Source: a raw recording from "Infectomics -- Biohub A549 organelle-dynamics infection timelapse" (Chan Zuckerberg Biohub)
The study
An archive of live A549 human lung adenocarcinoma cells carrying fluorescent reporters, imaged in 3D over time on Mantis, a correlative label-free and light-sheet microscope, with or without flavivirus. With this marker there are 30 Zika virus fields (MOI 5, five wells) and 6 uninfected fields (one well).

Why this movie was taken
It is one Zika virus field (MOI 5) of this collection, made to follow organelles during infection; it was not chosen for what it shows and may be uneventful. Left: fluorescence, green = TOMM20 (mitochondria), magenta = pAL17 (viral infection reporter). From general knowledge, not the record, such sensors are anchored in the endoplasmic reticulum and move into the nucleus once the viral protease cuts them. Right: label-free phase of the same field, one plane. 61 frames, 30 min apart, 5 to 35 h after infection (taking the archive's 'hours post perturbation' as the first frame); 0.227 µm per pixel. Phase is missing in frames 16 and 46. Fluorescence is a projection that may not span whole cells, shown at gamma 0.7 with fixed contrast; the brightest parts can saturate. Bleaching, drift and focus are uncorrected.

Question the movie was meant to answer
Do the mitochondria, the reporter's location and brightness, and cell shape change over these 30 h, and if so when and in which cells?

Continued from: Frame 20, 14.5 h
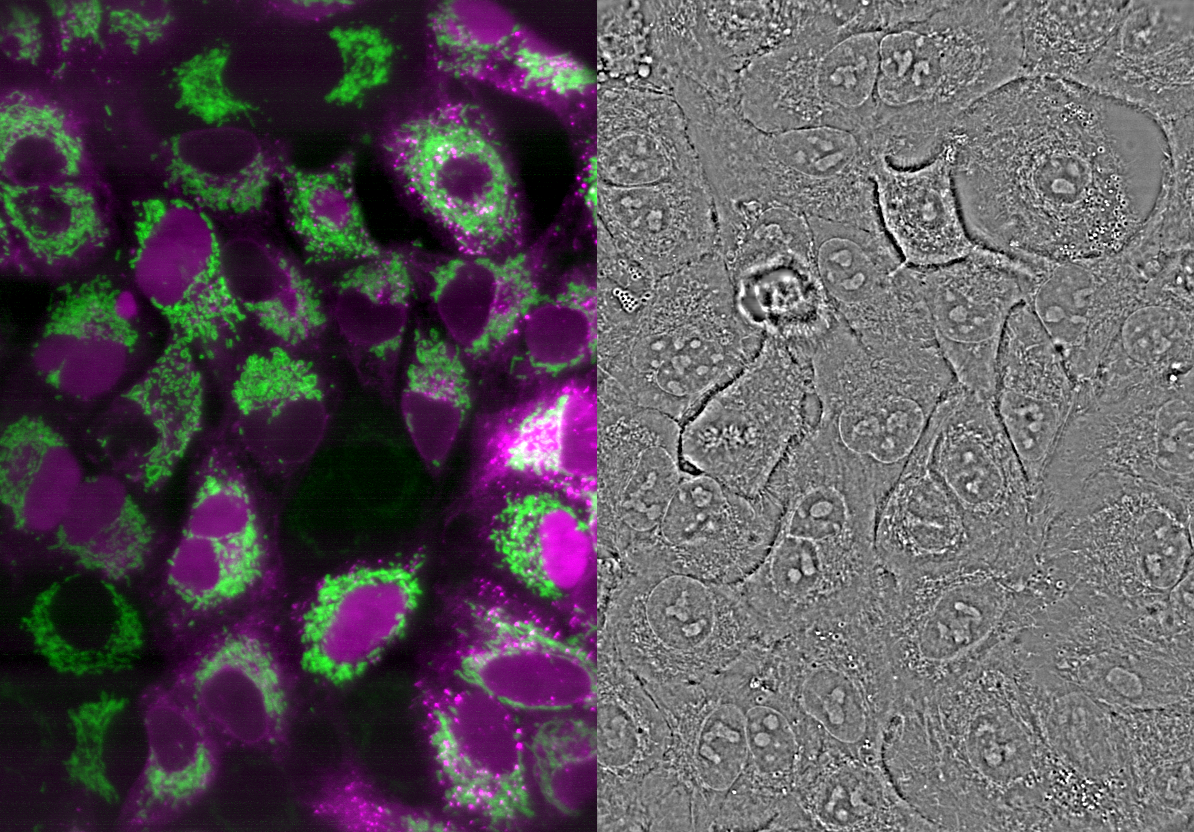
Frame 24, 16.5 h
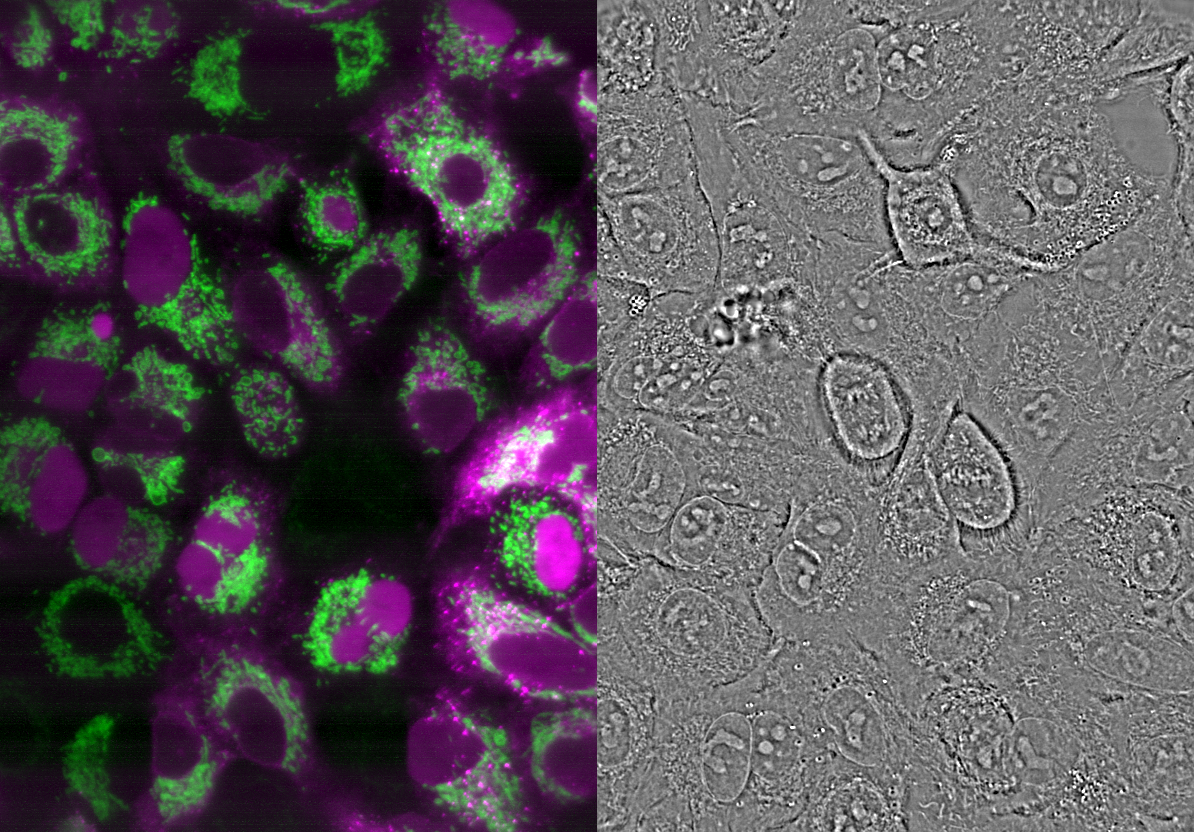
Cells with and without released reporter now take different paths: the first wave of release levels off while mitosis continues in other cells. The ring-forming cell divides by 15.0 h, and its daughters have flattened by 15.5 h. One carries distinct TOMM20 rings at 16.5 h, so division did not clear them. The neighbour closest to the dark region follows: its mitochondria form a cap beside the nucleus until 15.5 h, and by 16.0 h phase shows a metaphase-like plate among scattered short threads and rings. By 16.5 h one of the two poorly labelled cells in the dark region has also rounded up with a plate. Mitochondrial fission and detachment from microtubules would fit, as in other dividing cells.

The number of clearly nuclear pAL17 patches holds near 16, but release deepens within cells: the edge nucleus reaches more than four times its cytoplasm, and the paired nuclei about one and a half times. In the spindle-shaped cell, mitochondria begin to indent the bright nucleus at 15.5 h, and by 16.5 h it looks cleft. That places nuclear deformation a few hours after reporter release in that cell.

The dead cell's remnant breaks into granular debris, and a cell at the upper edge retracts by 16.0 h, cause unclear.

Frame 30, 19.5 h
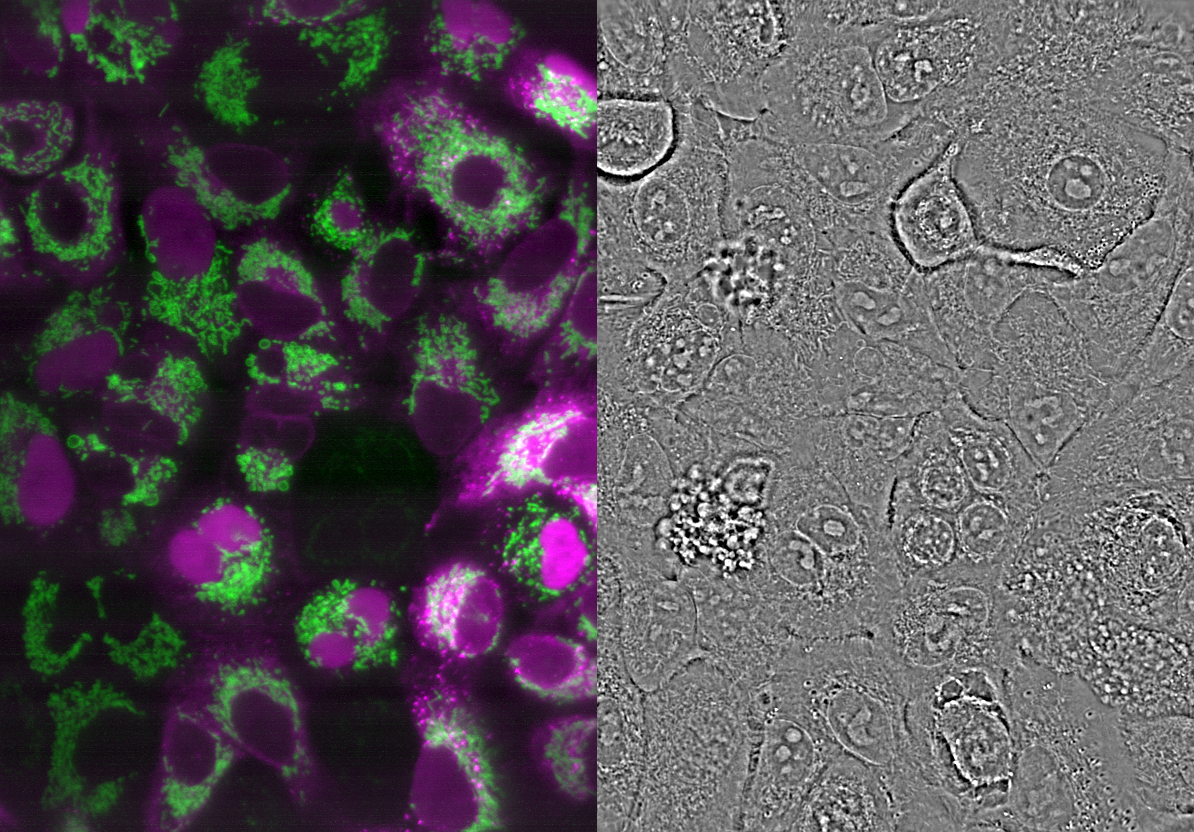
Cells keep dividing while one with released reporter dies and nuclei of others deform. The ring-forming cell's neighbour has split by 17.0 h, and TOMM20 rings are again distinct in its daughters by 19.5 h. The two poorly labelled cells in the dark region divide in turn, one by 17.0 h and the other, rounded at 17.5 h, by 18.0 h; together they leave four daughters with one nucleus each, so both divisions look ordinary. The lower-left cell divides by 17.5 h. A pAL17-rich edge cell mixes its reporter with mitochondria at 18.5 h and forms two round daughters by 19.0 h, so their nuclear signal cannot establish cleavage.

A nondividing cell whose nuclear pAL17 had risen to nearly twice its cytoplasm looks intact at 19.0 h but is a blebbed mass at 19.5 h, probably apoptosis after protease activity.

The spindle-shaped cell's bright nucleus separates into two lobes with mitochondria between them by 19.0–19.5 h. The paired nuclei beside the dark region belong to a cell that already had two nuclei hours before, so only the mitochondria crowding against them are new. Perinuclear Zika replication compartments [PMC10754076] could push nuclei aside, but nothing here labels them. The edge nucleus stays bright, now faintly indented.

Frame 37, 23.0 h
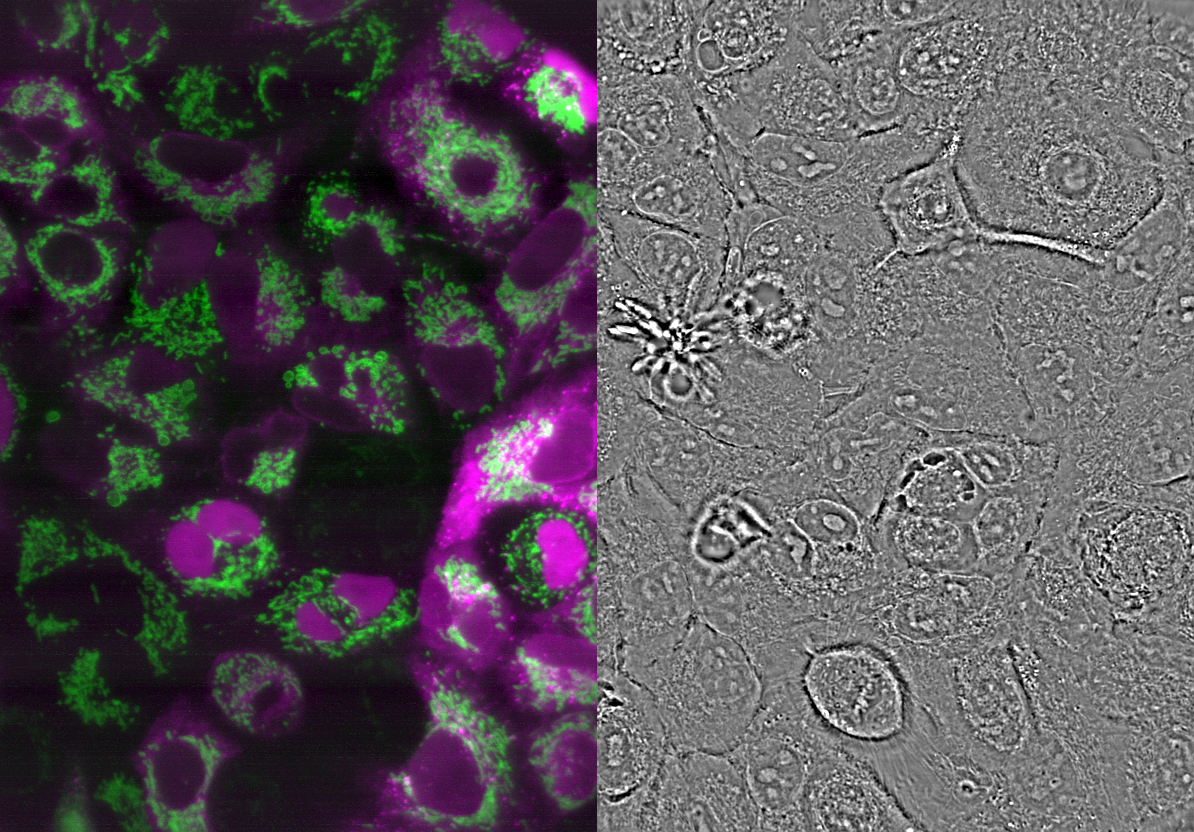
Nuclear deformation persists in cells that released pAL17, and another such cell dies. The spindle-shaped cell's bright nucleus is now two lobes, with reporter falling by about a third where mitochondria lie between them, so they are partly separated. The binucleate cell keeps its two bright nuclei pressed together beside a mitochondrial mass. In a third cell, a daughter of the pAL17-rich division, mitochondria cross the rounded nuclear zone by 22.0 h, but its reporter stays no brighter there than in the cytoplasm, so it shows neither cleavage nor certain clefting. Replication compartments pressing on nuclei would fit the first cell.

A nondividing cell whose nuclear pAL17 was about twice its cytoplasm is intact at 21.0 h, blebbed by 21.5 h, then carries radiating spiky processes, suggesting apoptosis. Two of the four cells that died or will be lost from view so far had clear release beforehand, but bleaching dims the whole field and most bright nuclei survive.

In the dark region, two neighbouring daughters of the later division contract by 21.5–22.0 h within a ring of clear spaces, while the other two look normal and spread. This may be early stress, cause unknown.

Divisions continue in other cells, and a lower cell forms a metaphase-like plate by 23.0 h.

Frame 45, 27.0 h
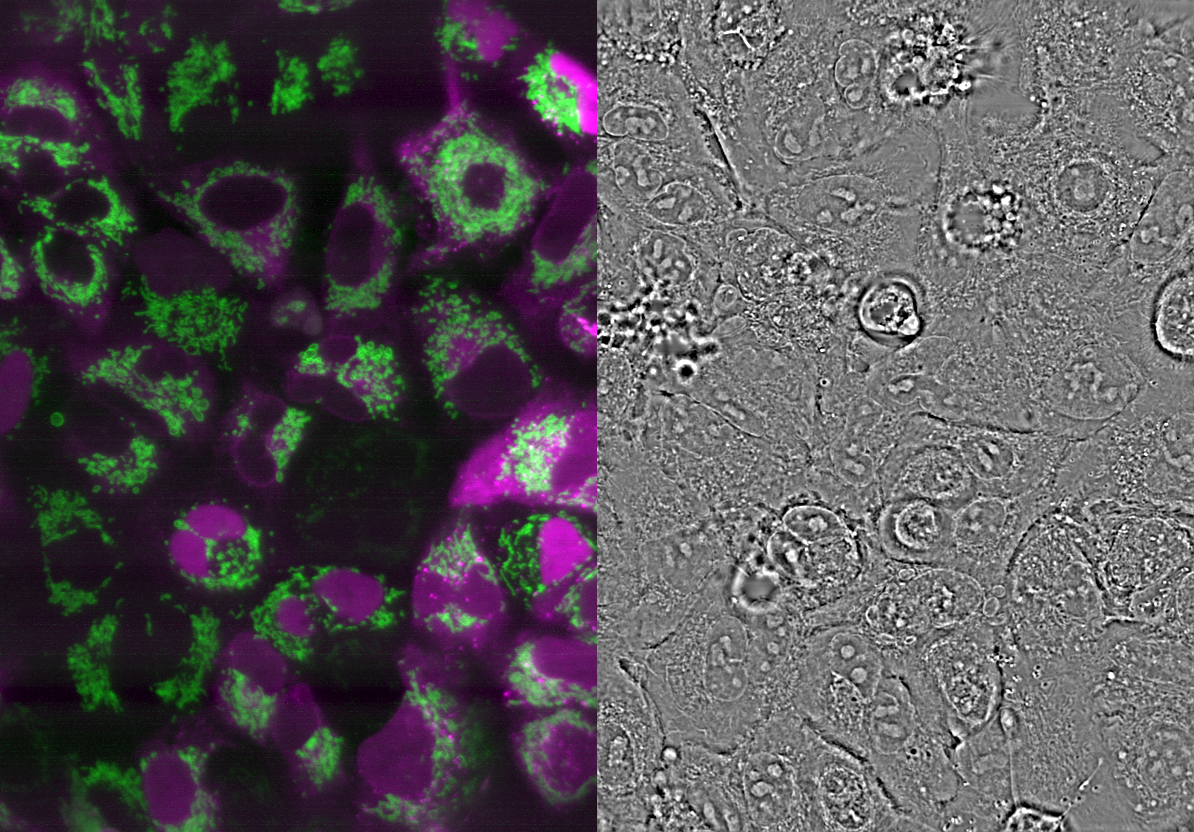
Cell death now speeds up: three cells die within about two hours. A nondividing cell with diffuse nuclear pAL17 becomes a coarse cluster of blebs by 25.0 h, then a compact remnant. The compact cell, contracted since 5 h, blebs by 26.5 h and loses its long process and TOMM20 network; its nucleus had held about three times the pAL17 of its cytoplasm for hours, so a viral contribution is plausible. A third, poorly labelled cell near the top, vacuolated at its border, blebs by 27.0 h. Blebbing fits apoptosis. Two uninfected fields imaged in the same way do not accumulate blebbed masses, so light exposure alone is a weaker explanation.

In surviving cells, the cleft nucleus of the spindle-shaped cell and the paired nuclei persist with mitochondria beside them. The edge cell joins them: its bright nucleus, indented since about 23 h, is pushed aside and flattened toward a broad zone of mitochondria. Release thus precedes deformation in two cells, as a perinuclear replication compartment might cause, though none is labelled.

The lower mitotic cell divides by 23.5 h. Its daughters spread; in one, nuclear pAL17 rises from well below its cytoplasm at 25.0 h to equal it by 27.0 h. Cycling continues alongside death.

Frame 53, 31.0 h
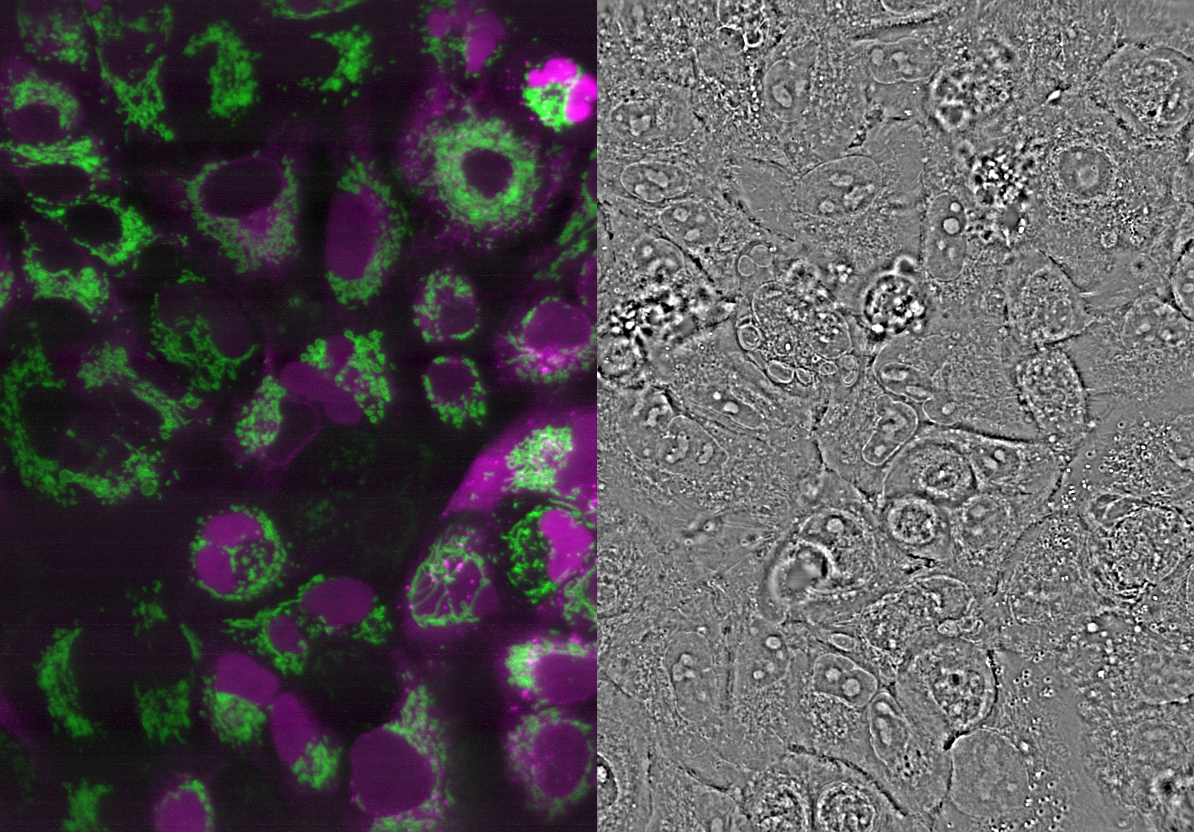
A second group of cells now releases pAL17. In the elongated cell above, which has not divided, nuclear reporter climbs from under half its cytoplasm at 27.0 h to about 1.4 times at 31.0 h. One daughter of the lower cell that divided at 23.5 h reaches about 2.4 times, well after mitosis. Below the compact dead remnant, a lobed nucleus beside ring-shaped mitochondria goes from a dark nucleus with a reporter-lined rim to about 1.3 times its cytoplasm, while its sister keeps the rim only, as uncleaved, ER-anchored reporter should. Sisters thus differ, and this nucleus was lobed before it filled.

In the cell below the bright wedge-shaped cell, mitochondria lengthen by 29.5 h and radiate across the nuclear region by 31.0 h. pAL17 is continuous beneath them, so they probably overlie one nucleus rather than divide it. Excess fusion would fit, but stress can also cause it. Near the upper edge, the very bright cell's nuclear reporter wraps around a mitochondrial mass.

A dying cell near the top, contracted and full of dark vacuoles from 28.0 h, collapses into debris by 31.0 h. Another cell's mitochondria shorten and move to its periphery; it rounds by 30.5 h and forms two daughters by 31.0 h.

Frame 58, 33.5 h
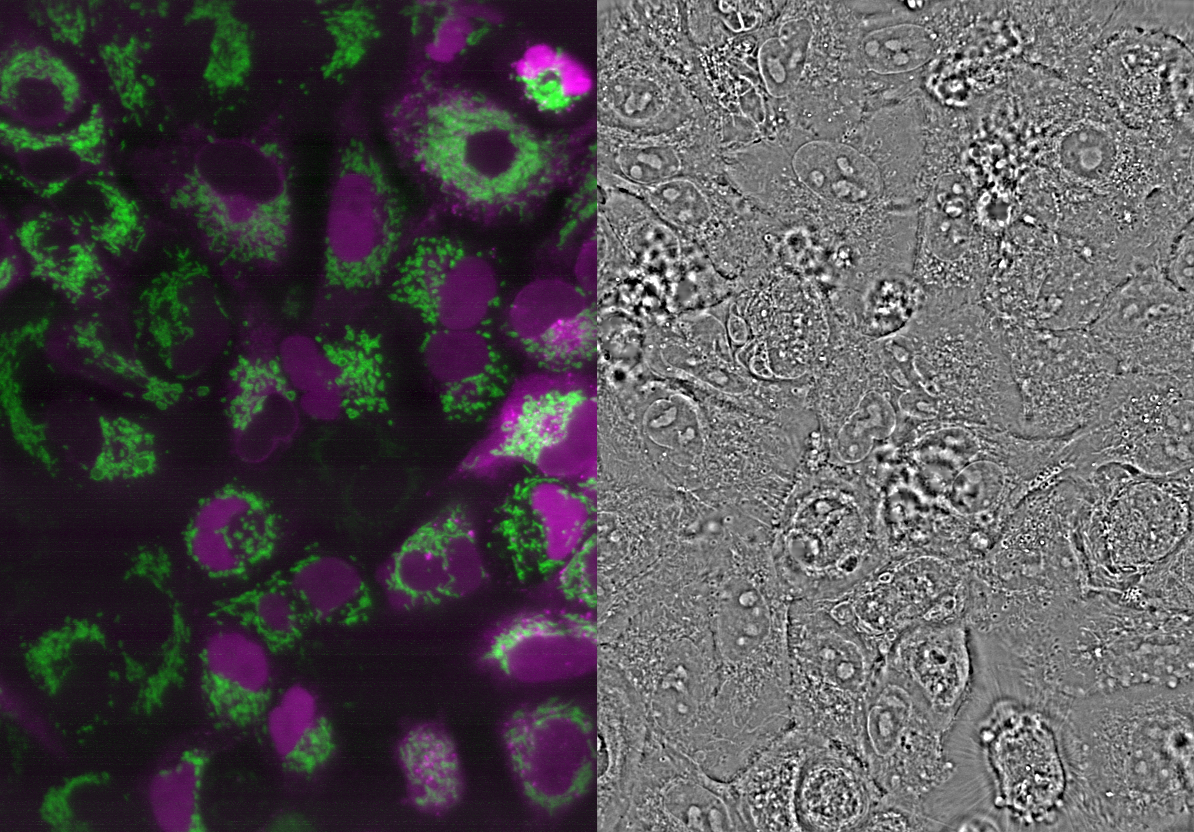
Division, death and late reporter release run side by side. The large cell near the bottom keeps a broad nucleus, dimmer in pAL17 than its cytoplasm, until 32.5 h; by 33.0 h it has contracted on retraction fibres with both markers around a dark central zone, and by 33.5 h it is a knobbly mass with the markers mixed. That fits mitosis with cortical blebbing, as in earlier divisions here, at least as well as apoptosis; daughters would settle it.

In the dark centre, the two rounded sisters that had contracted many hours earlier bleb from about 31.5–32.0 h, and nearby debris spreads, while nuclei beside them stay intact. They carry too little reporter to show protease activity. In the upper-left region, one cell's cytoplasm begins to open into clear compartments from about 32 h.

The new daughters' nuclei enlarge, and in one pAL17 goes from about equal to its cytoplasm at 32.0 h to twice it by 33.0 h. Earlier daughters here stayed near or below one, so cleavage is more likely than mitotic mixing. The elongated upper cell passes two and a half times.

The elongated mitochondria seen at 31.0 h shorten by 33.5 h, uncovering one continuous, angular pAL17 area. The elongation was transient.

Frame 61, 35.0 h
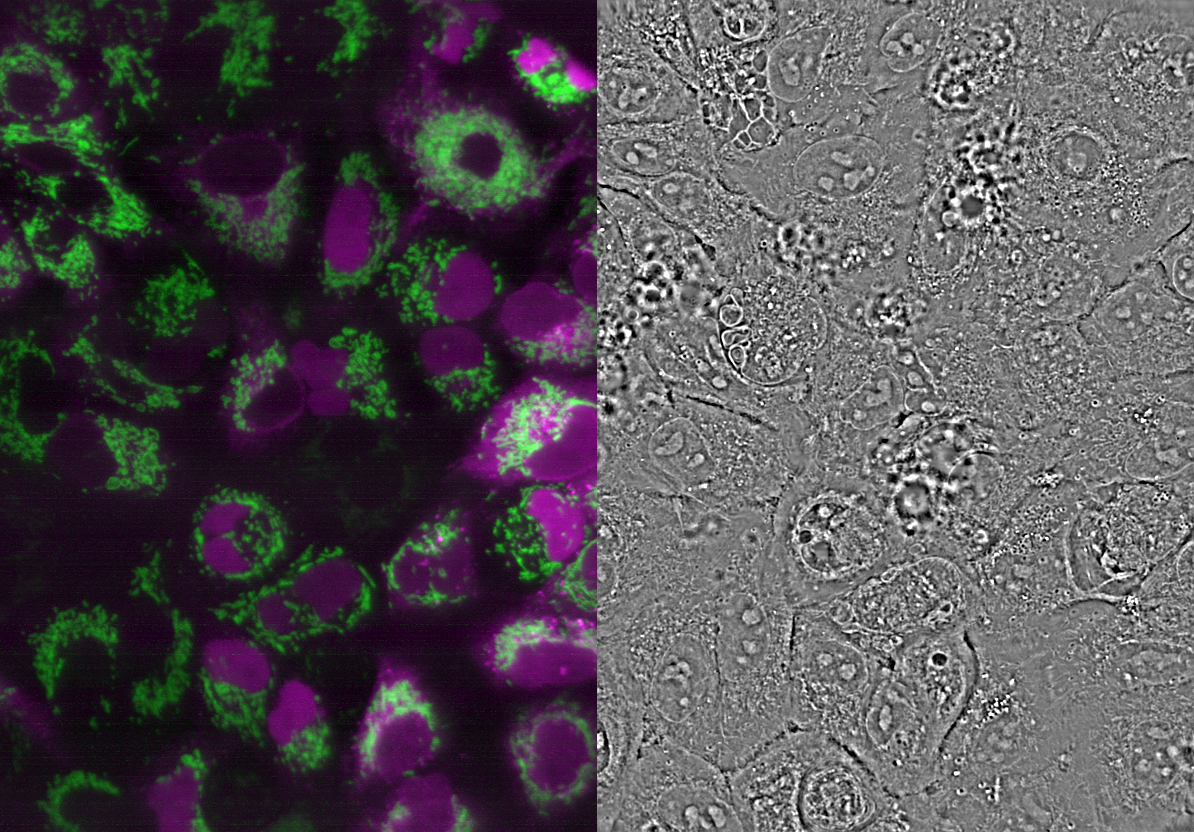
The cell near the bottom completes mitosis: by 34.0 h two flattened daughters lie there, one at the lower border, with TOMM20-marked mitochondria to one side of re-formed nuclei. The knobbly mass at 33.5 h was therefore probably late mitosis with cortical blebbing. Their nuclear pAL17 this soon does not establish cleavage.

Near the upper left, one cell's clear compartments enlarge into a foam, and the cell below it holds several round ones at its nuclear edge by 35.0 h. Swollen ER or endosomes would fit; Zika-infected neural progenitors form vacuoles as in paraptosis [PMC9555206], but neither cell shows strong nuclear pAL17 now.

The second group of released cells keeps brightening: in the elongated upper cell and a daughter of the 31.0 h division the nucleus holds about three and a half times its cytoplasm, and the lobed nucleus below the dead remnant nearly twice, while its sister still shows only a rim. The cleft and flattened nuclei persist. Over 30 h, reporter release spreads in two phases through a large minority of labelled cells, deformation follows in some, and mitochondrial shape fluctuates. Uninfected fields show neither comparable release nor accumulating death, so infection is the likeliest cause of those, cell by cell.

